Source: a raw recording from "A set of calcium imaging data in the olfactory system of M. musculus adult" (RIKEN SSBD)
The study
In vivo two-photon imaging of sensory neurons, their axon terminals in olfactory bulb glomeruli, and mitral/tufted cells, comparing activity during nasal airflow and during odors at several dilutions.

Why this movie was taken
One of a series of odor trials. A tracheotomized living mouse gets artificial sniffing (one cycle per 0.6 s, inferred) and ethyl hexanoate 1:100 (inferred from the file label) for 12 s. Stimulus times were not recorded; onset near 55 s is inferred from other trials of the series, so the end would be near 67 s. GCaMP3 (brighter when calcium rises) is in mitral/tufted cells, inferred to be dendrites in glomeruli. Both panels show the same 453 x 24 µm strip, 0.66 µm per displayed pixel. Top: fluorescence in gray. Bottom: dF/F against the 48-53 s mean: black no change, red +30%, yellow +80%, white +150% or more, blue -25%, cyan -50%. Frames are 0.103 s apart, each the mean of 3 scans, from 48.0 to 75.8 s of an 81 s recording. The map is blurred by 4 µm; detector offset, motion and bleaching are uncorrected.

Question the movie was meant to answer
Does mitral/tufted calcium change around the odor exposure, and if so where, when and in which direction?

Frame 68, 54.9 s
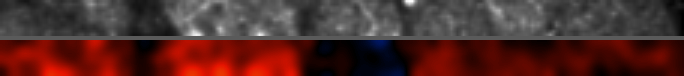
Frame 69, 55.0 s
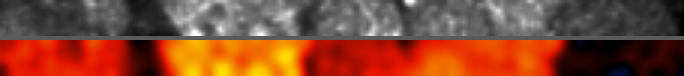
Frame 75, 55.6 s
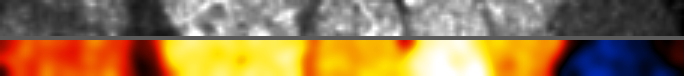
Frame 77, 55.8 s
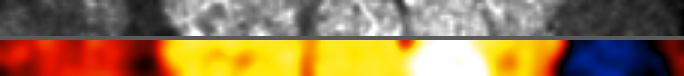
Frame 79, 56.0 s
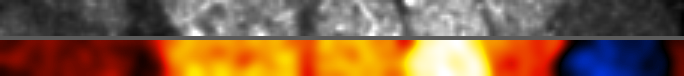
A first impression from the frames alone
The first and strongly recruited glomerulus falls silent, then below baseline, while odor is still driving its neighbours. Seen: tufts here lead the response at 54.9 s, peak near +100%, lose height sniff by sniff, cross their mean at about 59-60 s and stay low to about 70 s. The neuropil across the broad gap keeps pulsing to about +50% until nearly 67 s, so odor is still arriving and the failure is local. My notes report the same loss in three other trials. Inference: sensory neurons with high affinity may enter depolarization block or desensitize. Presynaptic or intraglomerular inhibition could give the same tuft signal. At this dose the best-matched glomerulus would be marked by an onset burst followed by silence, so a time-averaged map would understate it.

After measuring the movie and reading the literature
One odor-driven glomerulus goes quiet mid-odor, then rebounds
In four of four trials in one mouse, one relay station in the smell center answered the first few sniffs of a strong fruity odor, went nearly silent while four neighbours kept answering every sniff, and began pulsing again three to five seconds after the odor ended, for a reason these movies cannot show.

Mitral and tufted cells send dendritic tufts into glomeruli, each fed by one type of sensory neuron. In this mouse, artificially sniffing a strong dose of ethyl hexanoate for about 12 s, one large glomerulus (B) behaves unlike four responding neighbours. What follows holds for 1 glomerulus, 4 of 4 trials, one odor and one dose. The tests that would identify a cause (sensory terminals, dilutions, blockers, blanks) could not be run.

B responds in the earliest frame, together with A and 1-2 frames before C, D and E. It averages about twice its resting fluorescence for 2 s, then declines sniff by sniff to baseline by about 59-60 s. Its sniff modulation falls from 0.23 to 0.03 in the main movie while the neighbours keep 0.20-0.26. Split into small tiles, B is low late in the odor in 224 of 224 tile-trials; A, C, D and E never are, 0 of 592. Texture, saturation and drift checks are clean in all four trials. Single-plane imaging, averaging of 3 scans and ROI averaging did not create the effect, since the same processing shows pulses next door.

Several measurements limit the claim. A is as early as B and never fails. D is stronger and never fails. B is not completely silent, and it falls only slightly below its usual troughs between sniffs. Much of the fall below baseline can be loss of the pulsing that airflow alone caused.

After the odor, B stays quiet for 3-5 s, recrosses baseline at 70.7-71.8 s and climbs with each sniff to +0.65 to +0.78. The excerpt ends before this peaks or settles. C, D and E are also depressed after the odor, so B's lasting silence is not special; its return is. The phase of the returning pulses is nearer to B's odor phase, but neighbours shift in the same direction, so this does not prove residual odor.

I favour adaptation or depolarization block of B's sensory neurons, at about 45%, over growing inhibition in the bulb, at about 35%. The margin is small, and high receptor affinity is not shown.

The idea is known. The nearest paper I opened, a review, predicts that sensitive receptor neurons signal only the onset of a pulse sequence and then stay silent. A 2009 paper with a closely related title could not be read, nor could the likely source paper. What remains as possibly new is the in vivo sequence of burst, near silence and sniff-locked rebound beside glomeruli that keep pulsing.

Imaging sensory terminals of this glomerulus across dilutions would decide: terminals that pulse through the silence would reject a receptor-level origin.

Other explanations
1. Inhibition inside the bulb grows until it vetoes B, about 35%. For: local; F is suppressed throughout the odor (-0.13 to -0.22); suppression of mitral/tufted cells persists under GABA-B block; sensitive glomeruli are more non-monotonic, modelled by inhibition; C-E are depressed after odor too, so long-lasting suppression exists here; the return could be rebound from inhibition. Against: F is suppressed at once, B only after about 3 s; no inhibitory cell was imaged.
2. Depolarization block or adaptation of the mitral/tufted cells, or transmitter depletion, about 12%. For: local with slow recovery. Against: cytosolic calcium would be expected to stay raised in block (inference), whereas it falls.
3. Presynaptic GABA-B inhibition alone, about 5%. Against: its block changes size but not dynamics of inhalation-linked glutamate, though that was not tested on a 12 s strong odor in the part I read.
4. Artefact, under 3%. Against: unchanged texture, unaffected neighbours, four trials, recovery.
5. Odor or airflow failure: excluded as a common cause by pulsing in A, C, D and E.

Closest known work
PMC8369031 (passages opened), nearest opened: a review saying that sensitive receptor neurons would signal only the onset of a pulse sequence and then stay silent, while mildly driven ones follow it. Same idea; based on in vitro sensory neurons. Left as new: the sequence seen in one mitral/tufted glomerulus in vivo, beside neighbours that keep pulsing, with a sniff-locked rebound after odor.
PMC6666444, Lecoq, Tiret and Charpak 2009 (tried, not in open collection): possibly closer; known here by title only.
PMC8474650 (passages opened): output adapts more than input; 28 of 500 two-photon mitral/tufted measurements had on and off responses. Differs: repeated 3 s pulses; no silence beside sustained neighbours in the passages read.
PMC11908152 (passages opened): sensitive glomeruli are more non-monotonic, explained by inhibition; the authors say this is not rapid adaptation.
PMC8578712 (part opened): glutamate input adapts or is suppressed across inhalations; blockers reduce adaptation modestly.
PMC7198493 (passages opened): sensory neurons without OMP burst and fall silent through sustained depolarization; different cells and genotype.
PMC4585128 (passages opened): habituation after 30 s of odor attributed to the periphery; tested afterwards.

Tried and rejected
- Focus or drift: rejected in four of four trials (the a check printout was cut after two full trials).
- Repeated frames, saturation, offset: rejected.
- Projection or averaging: the strip is a single imaging plane, not a projection. ROI averaging could hide mixed regions, but every 8 px tile of B shows the loss. Each frame averages 3 scans, giving about 6 frames per 0.6 s sniff; the same sampling resolves pulses in A, C, D and E, so it did not create the silence. Out-of-plane tufts cannot be ruled out as part of the residual or regional differences.
- Excerpting: the film starts at 48.0 s and ends at 75.8 s of 81 s, so earlier history and the end of the rebound are unseen. The 48-53 s reference already contains airflow pulsing, so 'below baseline' depends on it; the loss of pulsing does not.
- B as uniquely first, uniquely strongest or fully silent: rejected.
- Post-odor silence as evidence special to B: rejected, C-E are depressed too.
- Rebound phase as proof of residual odor: rejected as weak.

